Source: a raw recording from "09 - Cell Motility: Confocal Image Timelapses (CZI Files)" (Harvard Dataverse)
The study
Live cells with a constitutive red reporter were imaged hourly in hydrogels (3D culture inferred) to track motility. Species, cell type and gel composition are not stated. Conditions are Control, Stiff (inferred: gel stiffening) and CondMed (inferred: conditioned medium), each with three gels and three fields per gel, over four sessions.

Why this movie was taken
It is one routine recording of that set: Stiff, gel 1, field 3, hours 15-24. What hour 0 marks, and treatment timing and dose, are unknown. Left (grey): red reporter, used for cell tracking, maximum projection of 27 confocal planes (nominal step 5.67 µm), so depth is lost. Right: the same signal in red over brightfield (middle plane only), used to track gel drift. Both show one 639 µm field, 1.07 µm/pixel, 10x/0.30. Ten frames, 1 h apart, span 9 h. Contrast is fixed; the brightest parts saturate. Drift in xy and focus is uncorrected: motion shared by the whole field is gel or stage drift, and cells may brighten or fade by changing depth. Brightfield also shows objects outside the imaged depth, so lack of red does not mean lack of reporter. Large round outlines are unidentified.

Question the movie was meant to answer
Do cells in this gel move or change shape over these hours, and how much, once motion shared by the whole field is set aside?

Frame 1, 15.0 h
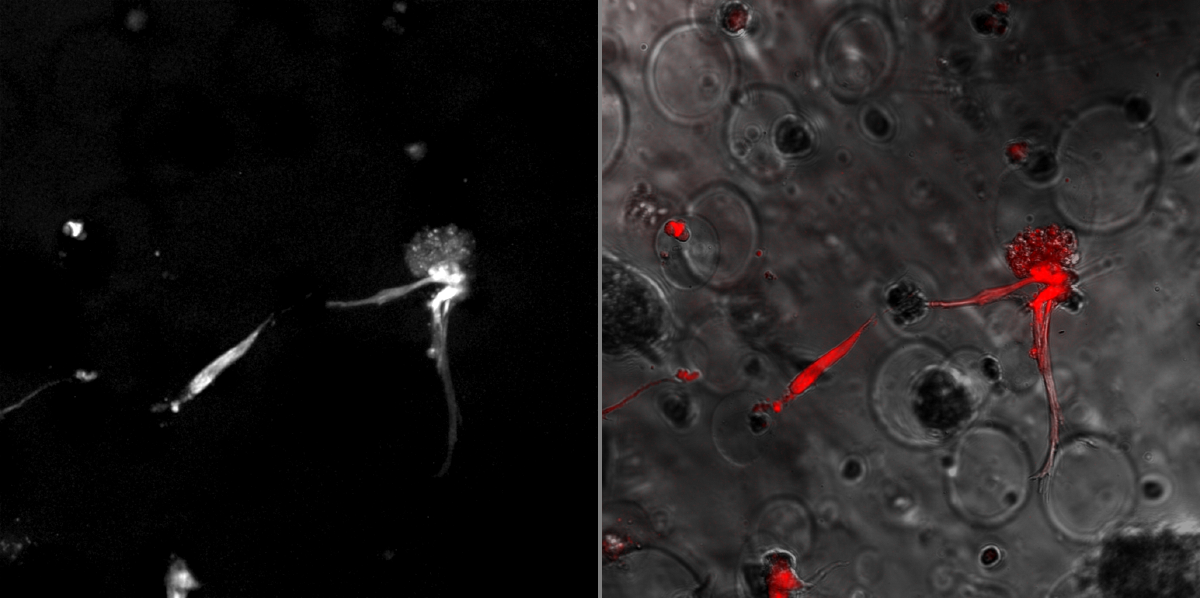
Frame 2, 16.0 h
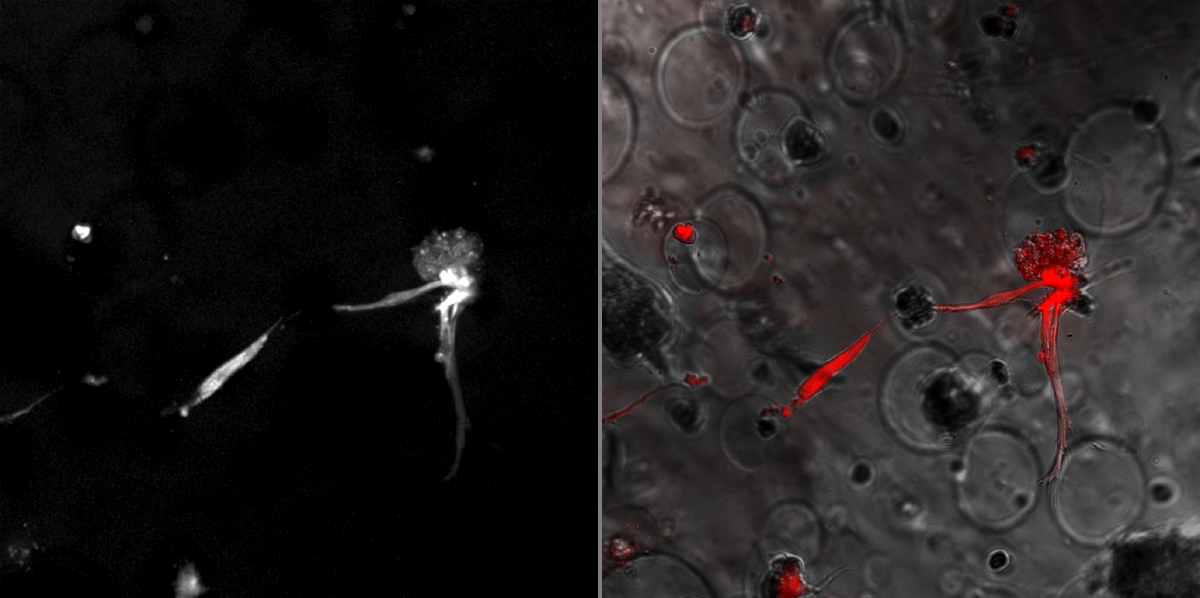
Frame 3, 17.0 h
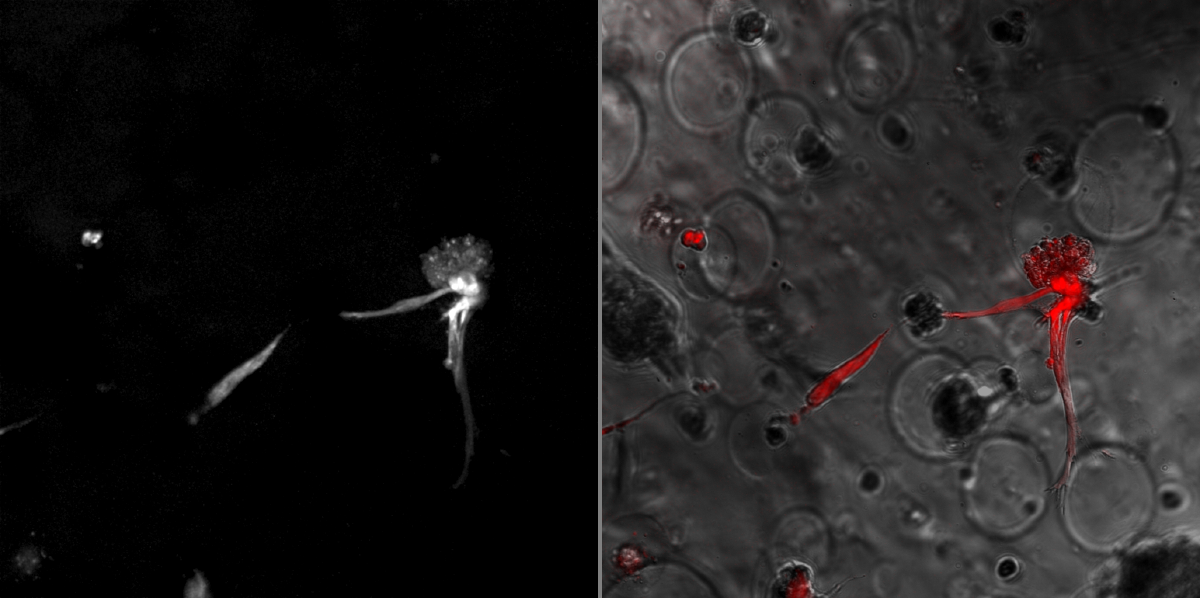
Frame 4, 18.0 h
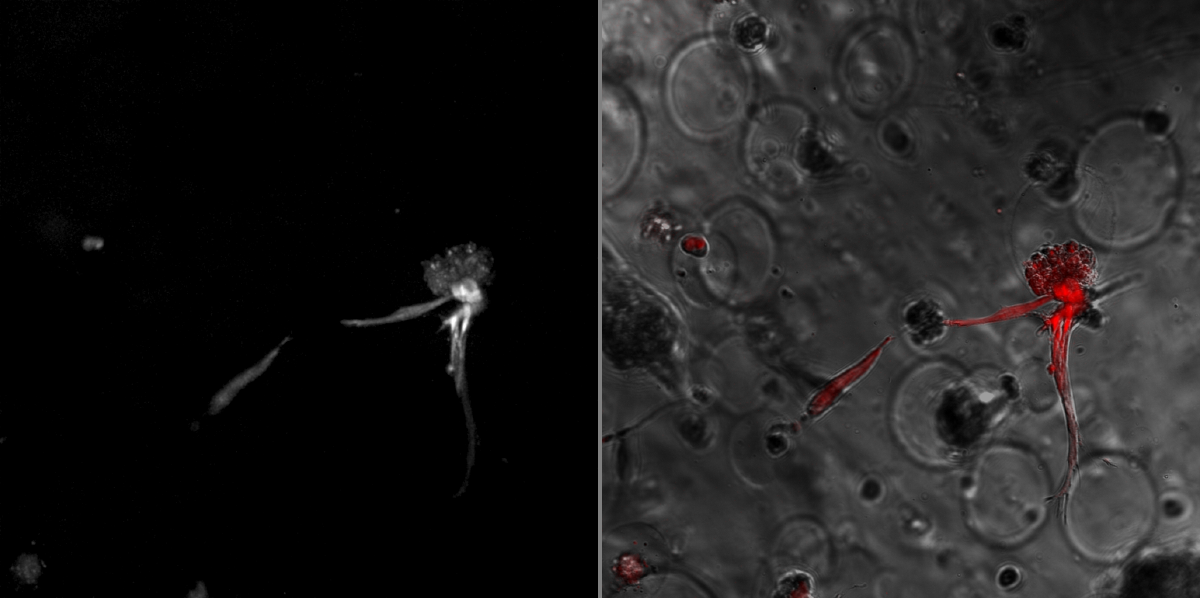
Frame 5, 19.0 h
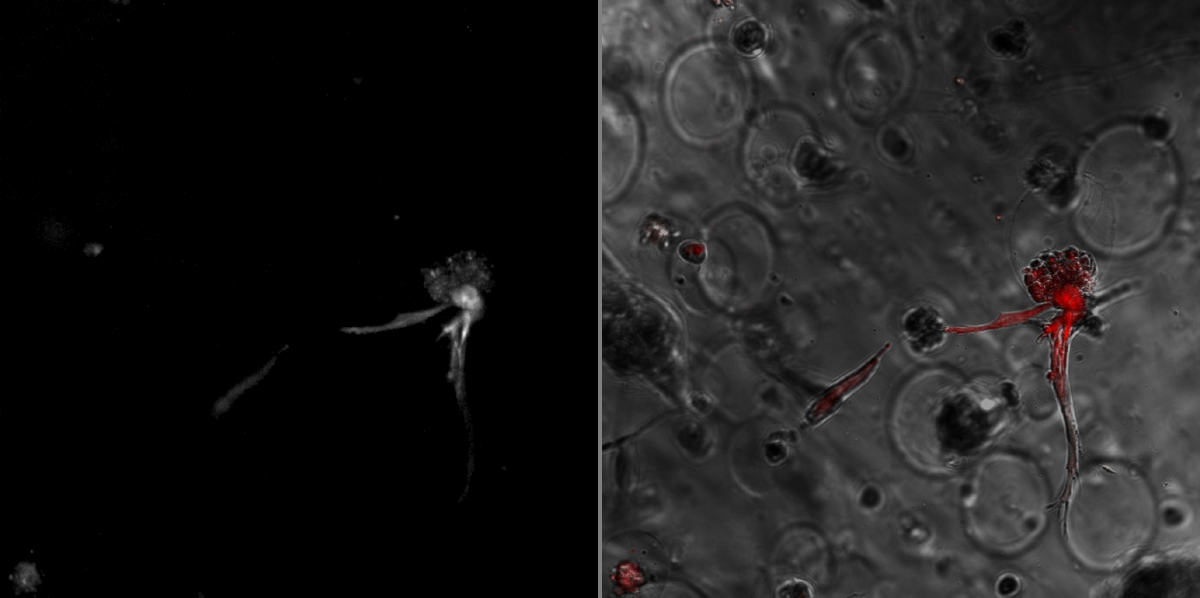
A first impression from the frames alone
The spindle loses nearly all its reporter while its outline stays clear in the middle brightfield plane, which strains the depth-loss explanation. Seen: the spindle falls from near saturation at 15-16 h to barely above background by 20-24 h. Its brightfield outline stays complete and looks at least as crisp late as early, although early reporter overlay hides the edge. From the background: the reporter is a maximum projection of 27 planes at 5.67 µm, nominally about 150 µm, and brightfield is the middle plane only. Inference: a cell clearly outlined in the middle plane should lie well inside the stack, so a modest depth shift should not remove it from the projection. Real reporter loss (leakage, falling expression, bleaching) or reduced excitation through the gel deserves more weight than the notes gave it. Low-NA brightfield has a long depth of field, so this is not proof.

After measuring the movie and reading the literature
Fading spindle cell: more likely focus shift
A spindle-shaped cell loses about 98% of its red signal in nine hours while staying visible in ordinary light, but 8 of the 10 largest tracked red objects in the field (itself included) fade and 2 appear, so a shift in imaged depth is a likelier cause than lost reporter, though without the separate planes this is not proved.

The test that would decide this, spindle intensity in every plane, cannot be run on projections, and several indirect checks went against the simplest depth story. The conclusion is therefore a judgement.

The fade is real: in this one cell the signal drops from 636 to about 10 units, mostly between 16 and 19 h, without meaningful saturation. The outline stays visible in brightfield.

The spindle is not alone. Of the ten largest tracked red objects, itself included, eight end at 24% or less of their start and two rise. One riser brightens at 17-19 h, when signal is falling across the session. Uniform dimming or bleaching does not do that; a change in sampled depth can. In the other field of the same gel, four of four large objects fade unevenly while smaller structures appear. In the Control and CondMed fields none of seven large cells fades; most dip at 18-20 h and recover, so the session-wide dip contributes but is insufficient. Brightfield texture there stays correlated with the start at 0.85 and 0.78, against 0.27 and 0.41 in the two gel-1 fields.

The first reader argued that a crisp late outline places the cell inside the stack. A transparent cell is hardest to see in exact focus and gains visibility with defocus, so that inference is weak. The red overlay had exaggerated the early lack of contrast; after undoing it, the halo still strengthens (right side 8 to 31 grey levels by frame 5) and widens from 11.5 to 16.25 pixels by frame 10. That is consistent with the spindle leaving focus, but is not a measured distance.

Against this reading: the nominal 150 um stack should hold a modestly displaced cell. Ring contrast does not predict fading elsewhere: one fading cell in Stiff gel 3 shows almost none of the change, the sister field's faders show little or a decrease, and one Stiff gel 2 cell shows it without fading. Stiff gel 2 loses brightfield correlation (0.30) with none of four large objects fading. The spindle's fluorescence narrows instead of blurring, possibly from clipping. A thinner effective depth is inferred from dark silhouettes and the record.

The maximum projection could itself produce the effect: it discards depth, and fixed contrast and black-level clipping hide weak signal. PMC10022679 already describes axial drift as a common problem; only this instance is added.

Verdict: observation confirmed; giving reporter loss more weight is not supported; depth artefact about 75%, reporter loss about 13%. In these gel-1 Stiff fields, projected brightness should not be read as viability or expression.

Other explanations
(a) Real loss of reporter from the spindle (leak, death, lower expression), about 13%. For: near-total loss; outline and texture persist; signal narrows without broadening; one cell in Stiff gel3 falls to 0.12-0.16 with almost no halo change while the other 2 of 3 end at 1.05-1.16. Against: 7 other objects in this field and 4 of 4 in the sister field fade in the same session, and 2 here rise.
(b) Photobleaching, about 4%. Against: fields recorded hourly in the same session mostly recover (0 of 7 Control and CondMed cells fade); loss is uneven here and 2 objects rise.
(c) Session-wide change in excitation, detection or medium, about 4% as sole cause. Seen and real, but large stable cells dip roughly 10-45% and mostly recover; the spindle falls 98% and does not. A contributor.
(d) Attenuation or shadowing through the gel, about 4%. Dark silhouettes show obstruction or exclusion; this could remove light locally, but does not simply explain new objects or the wider halo.
A mixture of (a) and depth loss cannot be separated.

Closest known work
Nearest opened: PMC10022679 (passages read). Drift in xyz is common in 3D time-lapse imaging and needs axial correction. Same problem; it treats registration in HUVECs with SiR-actin, not apparent reporter loss. 
PMC5832211 (passages read): transparent cells are almost invisible in brightfield; defocus makes phase visible. Same optical principle, different instrument.
PMC11355451 (listing only): stage drift in multi-position time-lapse; lateral.
A search for loss of cytosolic reporter as a death marker gave no close match in titles and openings.
Left as new: nothing general, only this instance.

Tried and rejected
Raw halo contrast: early values were lowered by the red overlay, so my first statement of a several-fold rise from those values is replaced by overlay-corrected ones. The correction assumes simple alpha blending and may be imperfect in bright pixels.
Ring contrast as a general marker of fading: fails in the other Stiff fields.
Fluorescence width as a test of defocus: half-maximum width narrows 10.75 to 5.5 px (frames 1-6), against simple blur; black-level clipping could cause it, not tested.
Halo spacing in microns: not reliable without calibration.
Object in Stiff gel2 field3 falling 981 to 33: cell at the frame edge that moved, still bright in the raw frames.
Whole-image sharpness: no consistent focus trend.
Brightfield correlation also drops with cell movement and xy shear, so it is indirect. Automatic objects in Stiff gel1 field1 and CondMed in a check include patches of background haze and were not counted as cells.

